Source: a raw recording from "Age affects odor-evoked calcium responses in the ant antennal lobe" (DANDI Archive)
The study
The authors image calcium in the antennal lobe of living clonal raider ants (Ooceraea biroi) given general odorants, alarm pheromones or paraffin oil solvent, and ask whether odour coding differs between young, nurse-like ants (about two weeks old) and older, forager-like ants (about two months old).

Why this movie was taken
It is one of many recordings in that comparison, not chosen for what it shows. A 20-day-old worker from the young group receives 48% propionic acid, a general odorant, triggered from 2.4 to 7.4 s. GCaMP6s (brighter when calcium rises) is in Orco-positive olfactory sensory neurons, whose axons end in the glomeruli. Right antennal lobe; up is lateral, right is anterior, though the picture may be rotated or mirrored. Top row: mean of 4 planes 25-70 µm deep; bottom row: mean of 4 planes 85-130 µm deep. Left: fluorescence; right: dF/F against the first 3 volumes (dark grey none, brighter a rise, black a fall). Two-photon, 40 volumes 1.21 s apart, 0-47.18 s; 0.385 µm per pixel. Only 8 of 33 planes are used, so some glomeruli are missed. Planes are aligned in x and y only: depth motion can cause flicker or bright and dark mottling, and bleaching slow dimming.

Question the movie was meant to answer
Does calcium in the antennal lobe change around the odour, and if so where, when and for how long?

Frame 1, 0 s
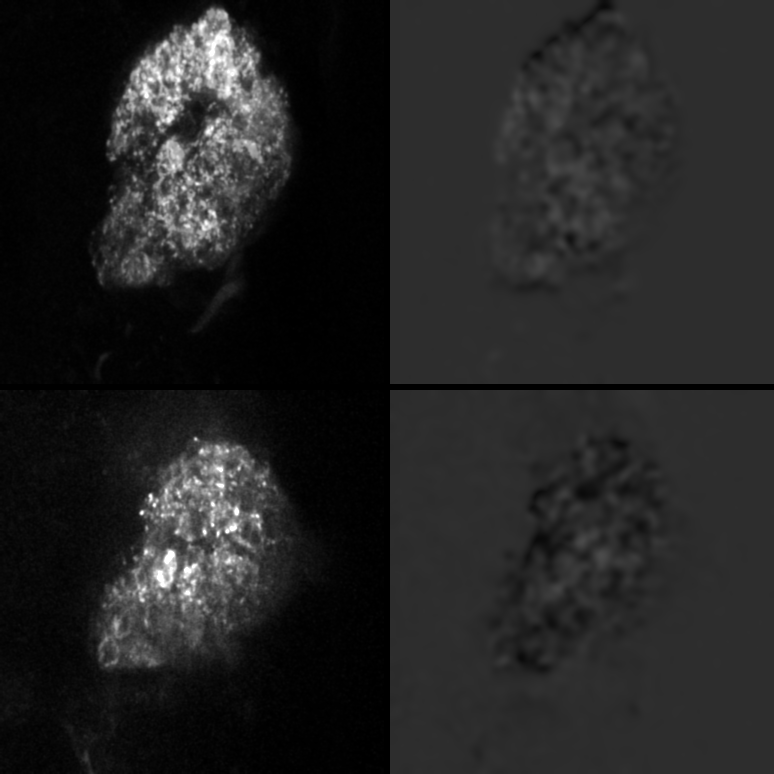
The right antennal lobe of this young worker is at rest, about 2.4 s before odour onset. GCaMP6s fills the axons of Orco-positive olfactory sensory neurons, whose cell bodies sit out in the antenna. From work in other insects, and in this ant, neurons sharing a receptor are thought to converge on the same glomerulus, where they synapse onto projection neurons and local interneurons, which are unlabelled here. An odour that opens Orco-receptor channels drives spikes down the axons, and calcium enters their terminals, so the set of glomeruli that brightens reports the sensory input to the brain. The clonal raider ant has around 500 glomeruli, and the axon terminals pack the lobe densely at both depths. Some deep glomeruli look like rings, probably because the axons end mainly in the outer shell, and the unlabelled core near the shallow centre may hold other neurons' processes or tracts.

Resting brightness differs between glomeruli, but that mixes axon density, GCaMP6s level and resting calcium. No glomerulus stands out in dF/F: the faint mottling and dark lateral rim fit small tissue movement. Propionic acid will test which inputs respond; in other insects, acids are often sensed largely by ionotropic receptors, so the Orco response could be sparse.

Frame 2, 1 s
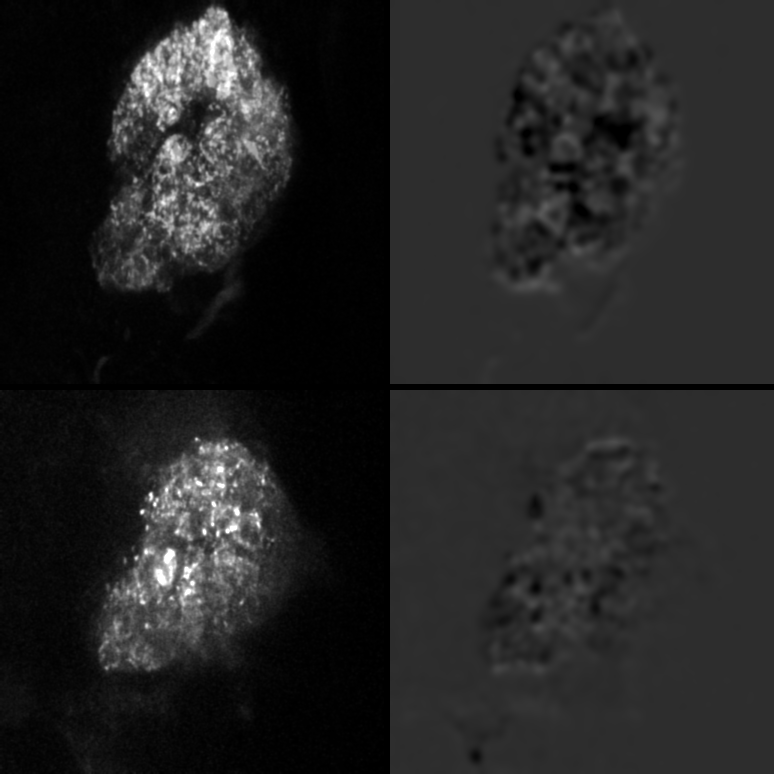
The lobe is still waiting for odour, and what changed over this interval is most likely its position rather than its activity. The axon terminals in the shallow planes now show a patchwork of small falls beside faint rises, which ignores glomerular borders. The fluorescence shows why: different slices of glomeruli have come into view, and the ring-like outlines at the medial end of the deep planes have largely disappeared. The brain has probably shifted in depth, perhaps pushed by muscle, gut or haemolymph movement, which are common in live insects.

A true calcium fall would be expected to dim whole glomeruli together, and GCaMP6s decays slowly, so abrupt losses in scattered fragments fit poorly. Small spontaneous changes in firing cannot be excluded. Because this volume is part of the baseline, a convincing odour response will need to fill a whole glomerulus and persist across volumes.

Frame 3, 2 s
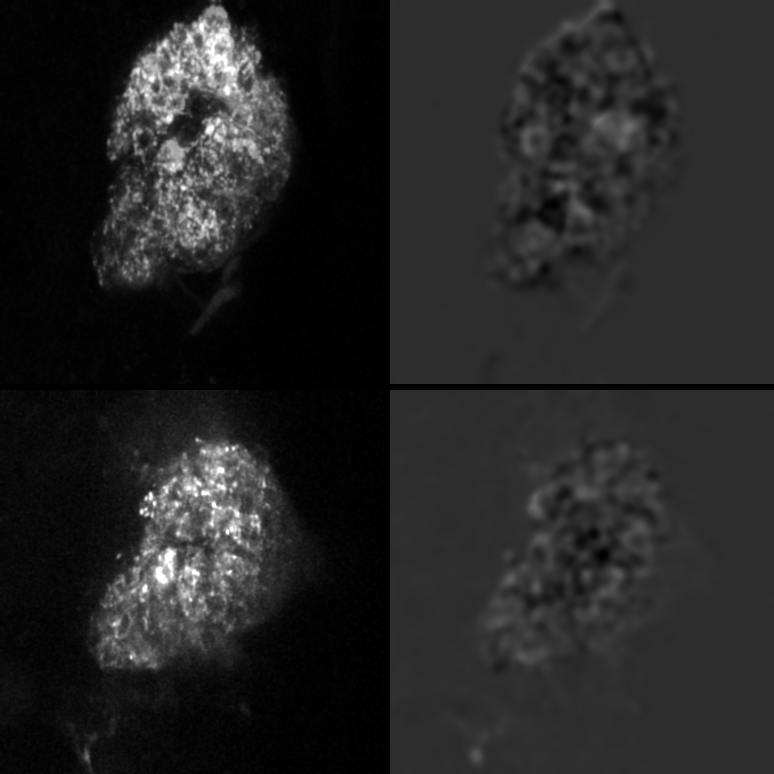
The lobe has reached the moment of the odour trigger, and its sensory terminals show no clear response yet; the brain still seems to be moving in depth. In the shallow planes, the patch just anterior to the unlabelled core has swung from a strong fall to a modest rise, while neighbouring terminals dim. Ring-shaped glomeruli now show laterally, and a branched process well outside the lobe reappears in the deep planes. Tissue sliding through the imaged planes explains these together better than a change in firing would.

The reversal is also partly arithmetic: all three volumes form the baseline, so a fall in one must be balanced by rises in the others. The anterior patch is broad enough to be worth following, but it could be returning tissue. Odour must still reach the antenna, open receptor channels and drive spikes to the lobe, so a response may lag. If any has begun here, the baseline would absorb part of it.

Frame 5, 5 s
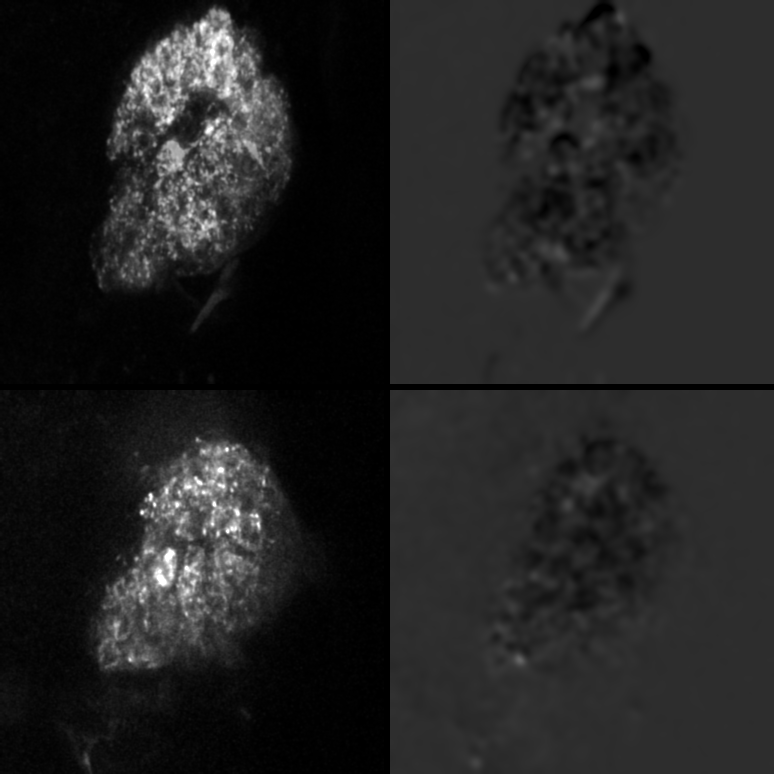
The odour has been on for about 2.4 s by trigger time, and the sensory terminals begin to lose signal instead of gaining it. Averaged over the lobe, GCaMP6s slips to about 8% below baseline in the shallow planes and 6% in the deep ones, most strongly at the lateral tip of the shallow lobe. The timing fits odour arrival: when this same ant was given isopropanol, its deep terminals first brightened in the equivalent volume. In *Drosophila*, some odours reduce the resting activity of odorant receptors and so lower basal firing (PMC5676773), and interneurons can inhibit the terminals presynaptically; either could lower calcium here.

Motion complicates the shallow lobe, where lateral rings still crisp at 4 s blur by 5 s and a process medial to the lobe gains a bright edge beside a dark one. The deep glomeruli, however, keep almost the same outlines as they dim, so displacement explains their fall less well. The dip is still small and needs later volumes to confirm it. The rise anterior to the unlabelled core persisted to 4 s and then vanished with the shift, so it was probably displaced tissue. No glomerulus shows a convincing rise.

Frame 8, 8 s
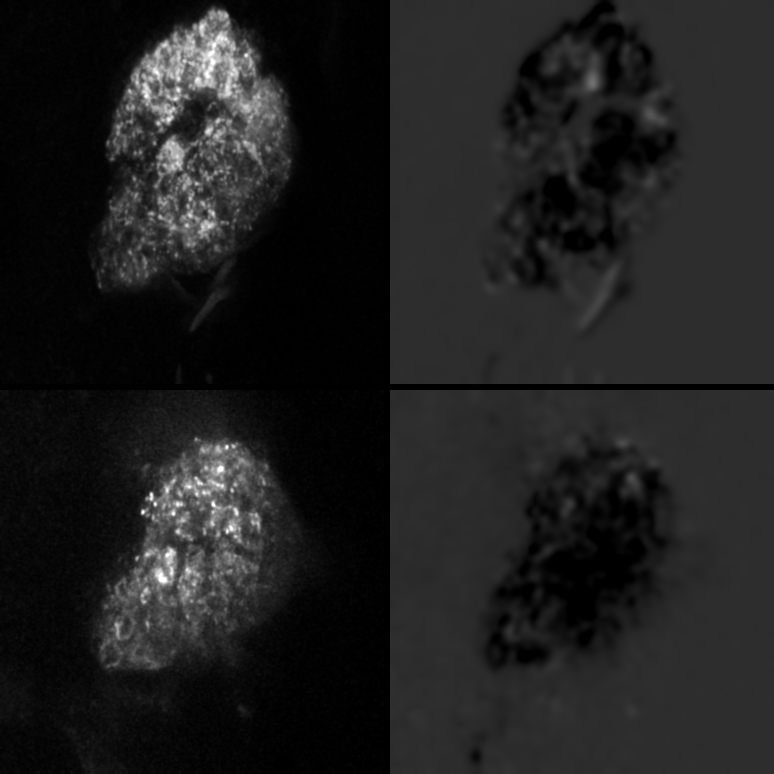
The sensory terminals lose signal through the second half of the odour pulse, and this fall is probably a real response rather than mainly displaced tissue. Deep GCaMP6s drops from about 6% below baseline at 5 s to 18% at 8 s, strongest in the middle of the lobe, yet the glomeruli there keep the same outlines while they dim. In the shallow lobe, terminals anterior and medial to the unlabelled core darken in rounded, roughly glomerulus-sized patches. A second propionic acid trial in this ant, and trials in two other ants, show similar falls starting within the same few seconds, whereas isopropanol makes this ant's terminals brighten strongly. Bleaching alone would not switch with the odour.

The movie does not show the cause. Propionic acid may close odorant-receptor channels that are partly open at rest, as inhibitory odours do in *Drosophila* (PMC5676773), or drive interneurons that inhibit the terminals. GCaMP also dims in acid, so acidification of the axons by a concentrated weak acid is another guess. The brain still moves a little, with rings shifting at the deep medial end and the branched process outside the lobe fading, so edge changes stay ambiguous.

A small shallow patch lateral to the core, raised since 5 s, is brighter now, and a new anterior rise needs confirming.

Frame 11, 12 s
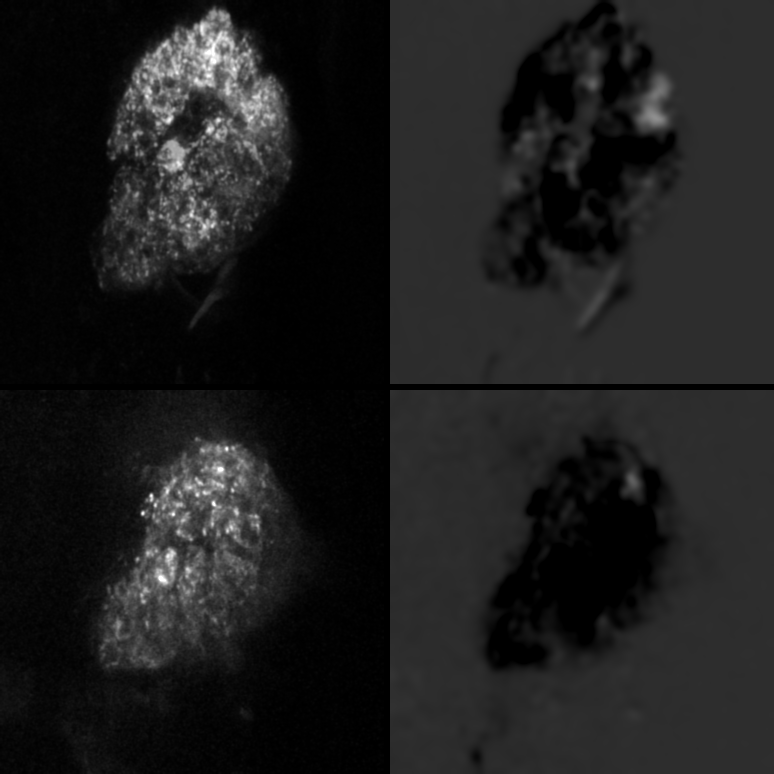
The sensory terminals keep losing signal after the odour pulse, except in one anterior group that rises. The fall is steady rather than sudden, reaching about 28% below baseline in the deep lobe and 19% in the shallow lobe by 12 s, when it covers nearly all the deep lobe. Its outlasting the pulse does not argue against odour. In this ant's isopropanol trial the rise also grew until about 12 s and took about 12 s more to fall by half, so odour, or the neurons' response to it, lasts well beyond 7.4 s. Reduced receptor activity or presynaptic inhibition would therefore be expected to deepen over this interval. The deep glomeruli remain recognisable as they dim, although some drift is visible at the medial end, and slow bleaching may add to the loss.

In the shallow lobe, the anterior group climbs from about 5% above baseline at 8 s to 30% at 12 s in the same place. It could be a delayed excitatory input or rebound firing, but the tissue there also becomes more crisply granular, so newly exposed terminals may contribute. A second propionic acid trial in this ant shows a fall there, which weakens it as an odour response. The shallow patch lateral to the core fades, while a small deep patch near the anterolateral edge brightens.

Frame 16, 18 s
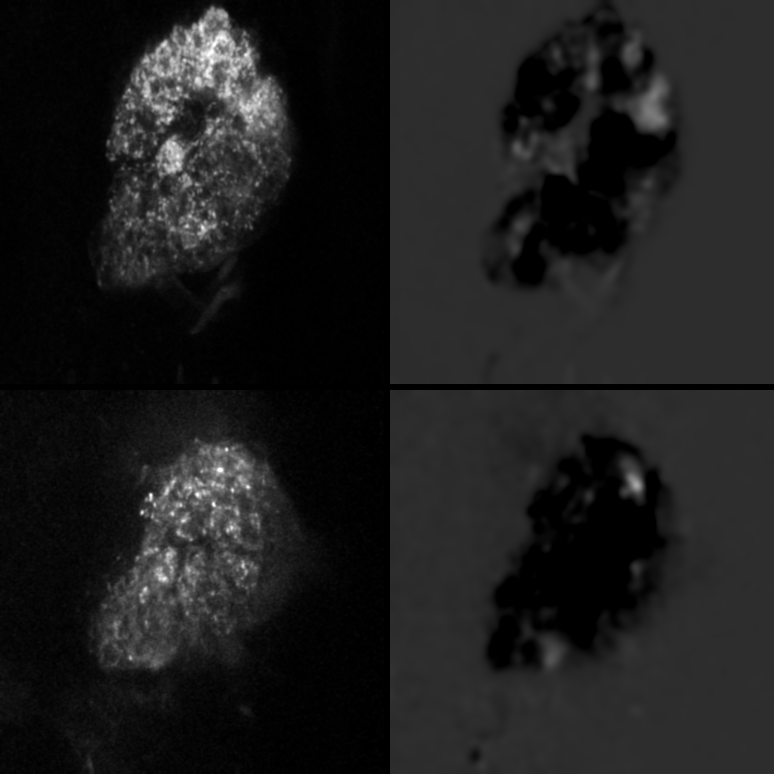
The sensory terminals settle into a lasting pattern of losses and a few gains, now more than 10 s after the odour pulse. The loss levels off rather than growing: the deep lobe moves only from about 28% to 31% below baseline, and the shallow lobe stays about 21% below. Bleaching alone should not have slowed so soon, so a suppressed state that has reached its floor fits better. Shallow losses form rounded, sharply bordered areas, as suppression of particular inputs would. The deep planes show much the same tissue from volume to volume, although the bright pair of glomerular profiles near the posterior edge changes shape as it dims, so displacement contributes locally.

The anterior group in the shallow lobe holds about 30% above baseline without decay. Persistence alone is not suspicious, because this ant's response to isopropanol also lasts tens of seconds. The deep anterolateral patch brightens in place to about 45% above baseline. A rise recurs there, and at the deep medial edge, in this ant's second propionic acid trial, so both are reasonable candidate inputs, though late ones; a displacement that repeats with each trial could also produce them.

Faster movement rides on this, as the process medial to the lobe switches between single and forked, and a shallow medial-edge rise at 16-17 s vanishes by 18 s.

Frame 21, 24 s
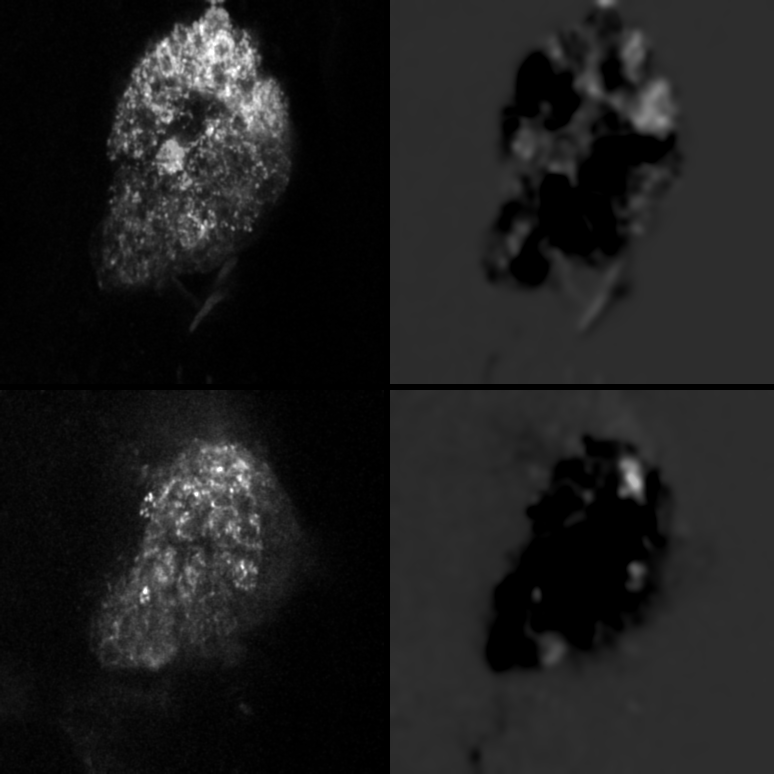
The sensory terminals hold their pattern of losses and gains, now about 17 s after the odour pulse, while the lobe moves through the imaged planes. The deep loss stays near 30-35% below baseline without recovering. That is still compatible with odour-driven suppression, because this ant's response to isopropanol has only half decayed by the same time. A nearly flat floor fits continuing drift or bleaching as the sole cause less well.

The deep anterolateral patch is strongest at 19, 22 and 24 s and weaker between, swinging between roughly 35% and 75% above baseline. Calcium in terminals loaded with a slow indicator would not be expected to halve and double from one volume to the next, so movement probably modulates it. The deep medial-edge patch climbs more smoothly to a peak at 22 s, while the branched process outside the lobe shows at 21-23 s. The two ends do not simply alternate, so no single tilt explains them. Some real input may lie beneath the swings.

The shallow lateral tip gains a bright cap at 22 and 24 s, which changes too abruptly to be firing alone. The shallow anterior group stays raised, and a deep anterior cluster of terminals brightens and persists. Both could be lasting inputs or terminals moved into view.

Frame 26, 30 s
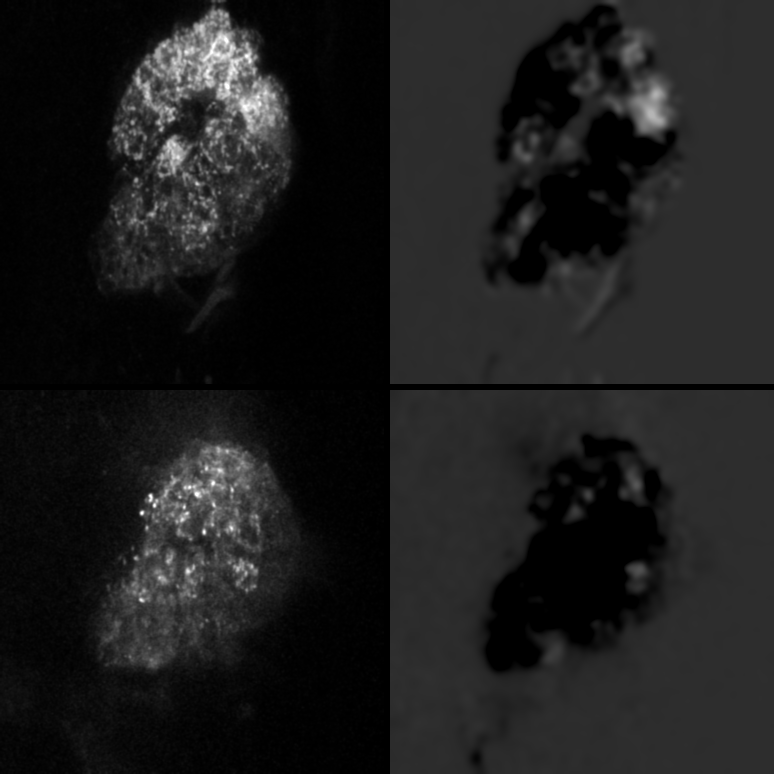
The lobe keeps moving through the imaged planes, then shifts abruptly between 29 and 30 s; its sensory terminals show no new event that looks odour-driven, more than 20 s after the pulse. The deep anterolateral and medial-edge patches brighten together at 27 and 29 s and dim together at 25 and 30 s. The process medial to the lobe appears single at both peaks and forked at 28 and 30 s, so tissue position probably sets these swings. Opposite ends now change in step, which suggests a shared depth movement, at least here. The lobe-wide loss holds through it, with deep signal still about a third below baseline.

By 30 s the lateral-tip cap is lost, posterior shallow losses spread, and the compact bright glomerulus beside the core becomes looser while ring-like outlines sharpen nearby. New slices through terminals explain that better than sudden silencing. The shallow anterior group survives the jump and steps up from about 30% to 55% above baseline, a single-volume rise that coincides with the new slice. The small deep anterior patch also survives. Prolonged drive remains possible, but neither followed the odour promptly or shows a clear decay.

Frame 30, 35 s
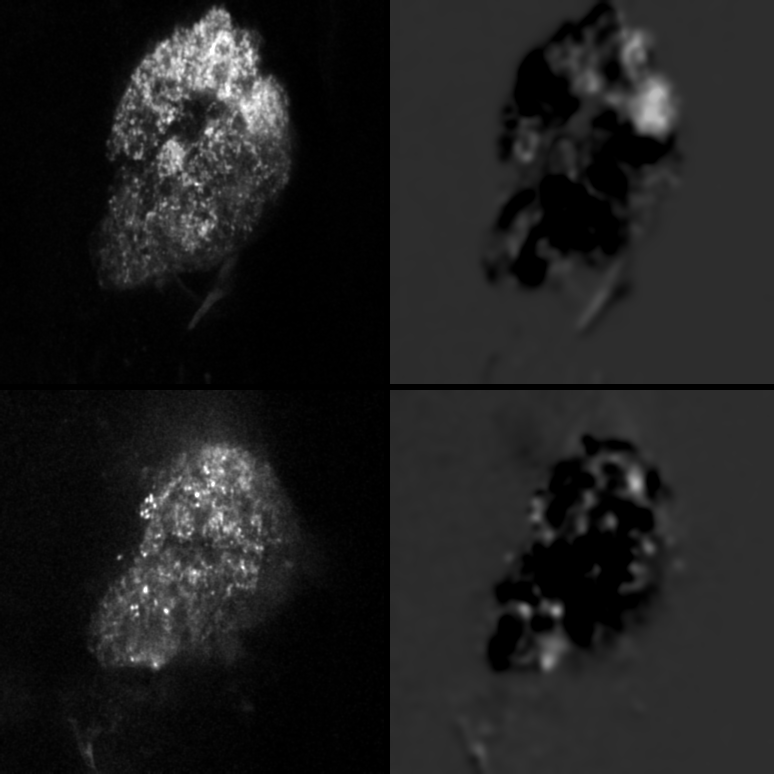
The deep lobe slides into slices unlike those seen earlier, and this movement, rather than renewed odour input, probably explains much of the break-up in its loss. Mean deep signal recovers modestly, from about 35% to 25% below baseline between 30 and 35 s. The medial-edge patch returns by 31 s. Bright puncta appear nearby at 33 s, when the branched process outside the lobe is clear again, and they persist at lower brightness. The anterolateral patch strengthens, and small spots emerge along the posterior edge by 35 s. Axon terminals firing because of odour should brighten as whole glomeruli, not as scattered puncta alongside movement outside the lobe. Recovery from suppression could add to the gains, but these frames cannot isolate it, and the middle of the deep lobe stays about 40% below baseline.

The deep loss is therefore partly reversible, so bleaching cannot account for all of it. The deep anterior patch now weakens as its bright cluster of terminals breaks up, so displacement probably shaped it too. In the shallow lobe, where the view resembles earlier volumes more closely, the glomerulus beside the core looks compact again. The anterior group keeps rising, to about 70% above baseline nearly 28 s after the pulse ended, which is not how a response to a short pulse would usually fade.

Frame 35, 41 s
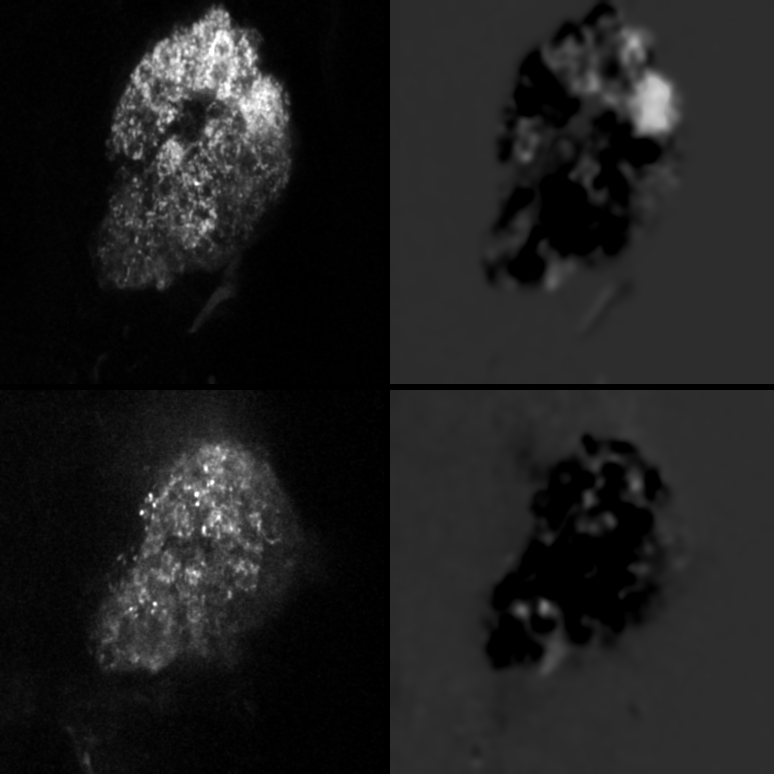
The deep lobe reaches its most unfamiliar slice at 38-39 s and then swings part of the way back toward its earlier position, but its sensory terminals do not regain their signal. At 38 s the medial-edge and anterolateral patches are strong together, and the process outside the lobe curls into view. By 40-41 s both patches and the posterior puncta fade, and the loss closes over the deep lobe again, to about 31% below baseline. Individual terminals come and go with this swing, as slices through tissue would. If missing tissue were the whole cause, a view closer to the starting anatomy should look brighter. Its staying dim favours a lasting fall in the terminals themselves, by suppression or some bleaching, although the match is only partial.

The shallow anterior group moves the other way: it brightens to nearly double its baseline and fills out between 39 and 41 s, about 33 s after the pulse ended, as ring-like outlines sharpen around the shallow core. No known stimulus occurs here, so fresh odour drive is unlikely. Its rise is most simply explained by densely labelled terminals moving into the shallow planes, although spontaneous or lingering activity in these axons cannot be excluded.

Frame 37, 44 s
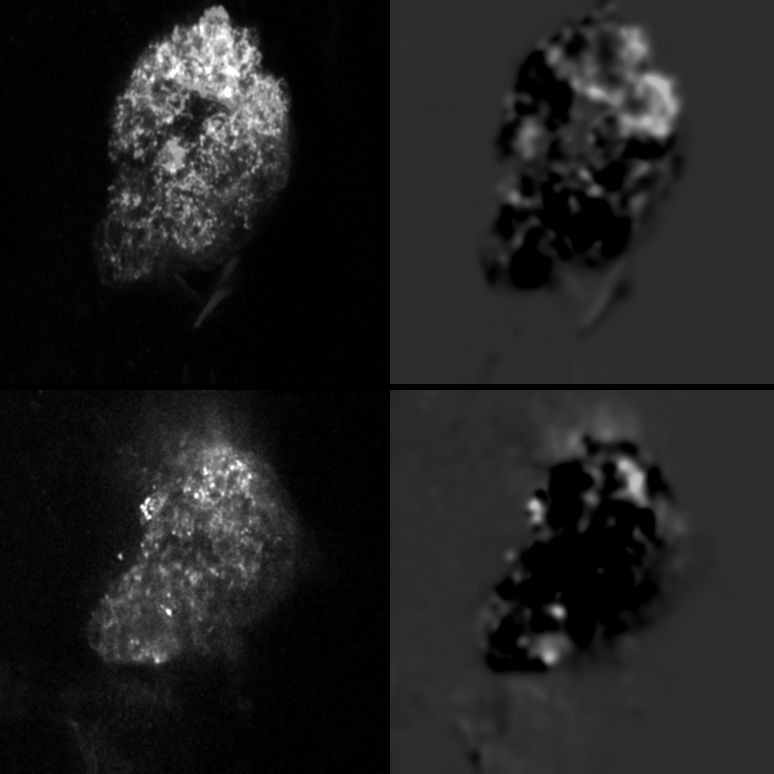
The lobe holds nearly still from 41 to 42 s, then jumps to a new position by 44 s, and the sensory terminals still show nothing that looks like fresh odour input, about 36 s after the pulse. In the single volume after 42 s, the shallow anterior group changes from a compact, hazy rise to a bright rim around a dimmer middle, and its axons become crisply granular. A decay of calcium could dim these terminals but would not redraw their arrangement; a new slice through the same glomeruli would, which strengthens the case for displacement.

In the deep lobe, the anterolateral and medial-edge patches brighten together and a posterior cluster of puncta sharpens, while the central loss persists. The process medial to the lobe is forked as they brighten, so its shape is not the simple depth marker I suggested at 30 s; the brain probably tilts or deforms as well as moving in depth.

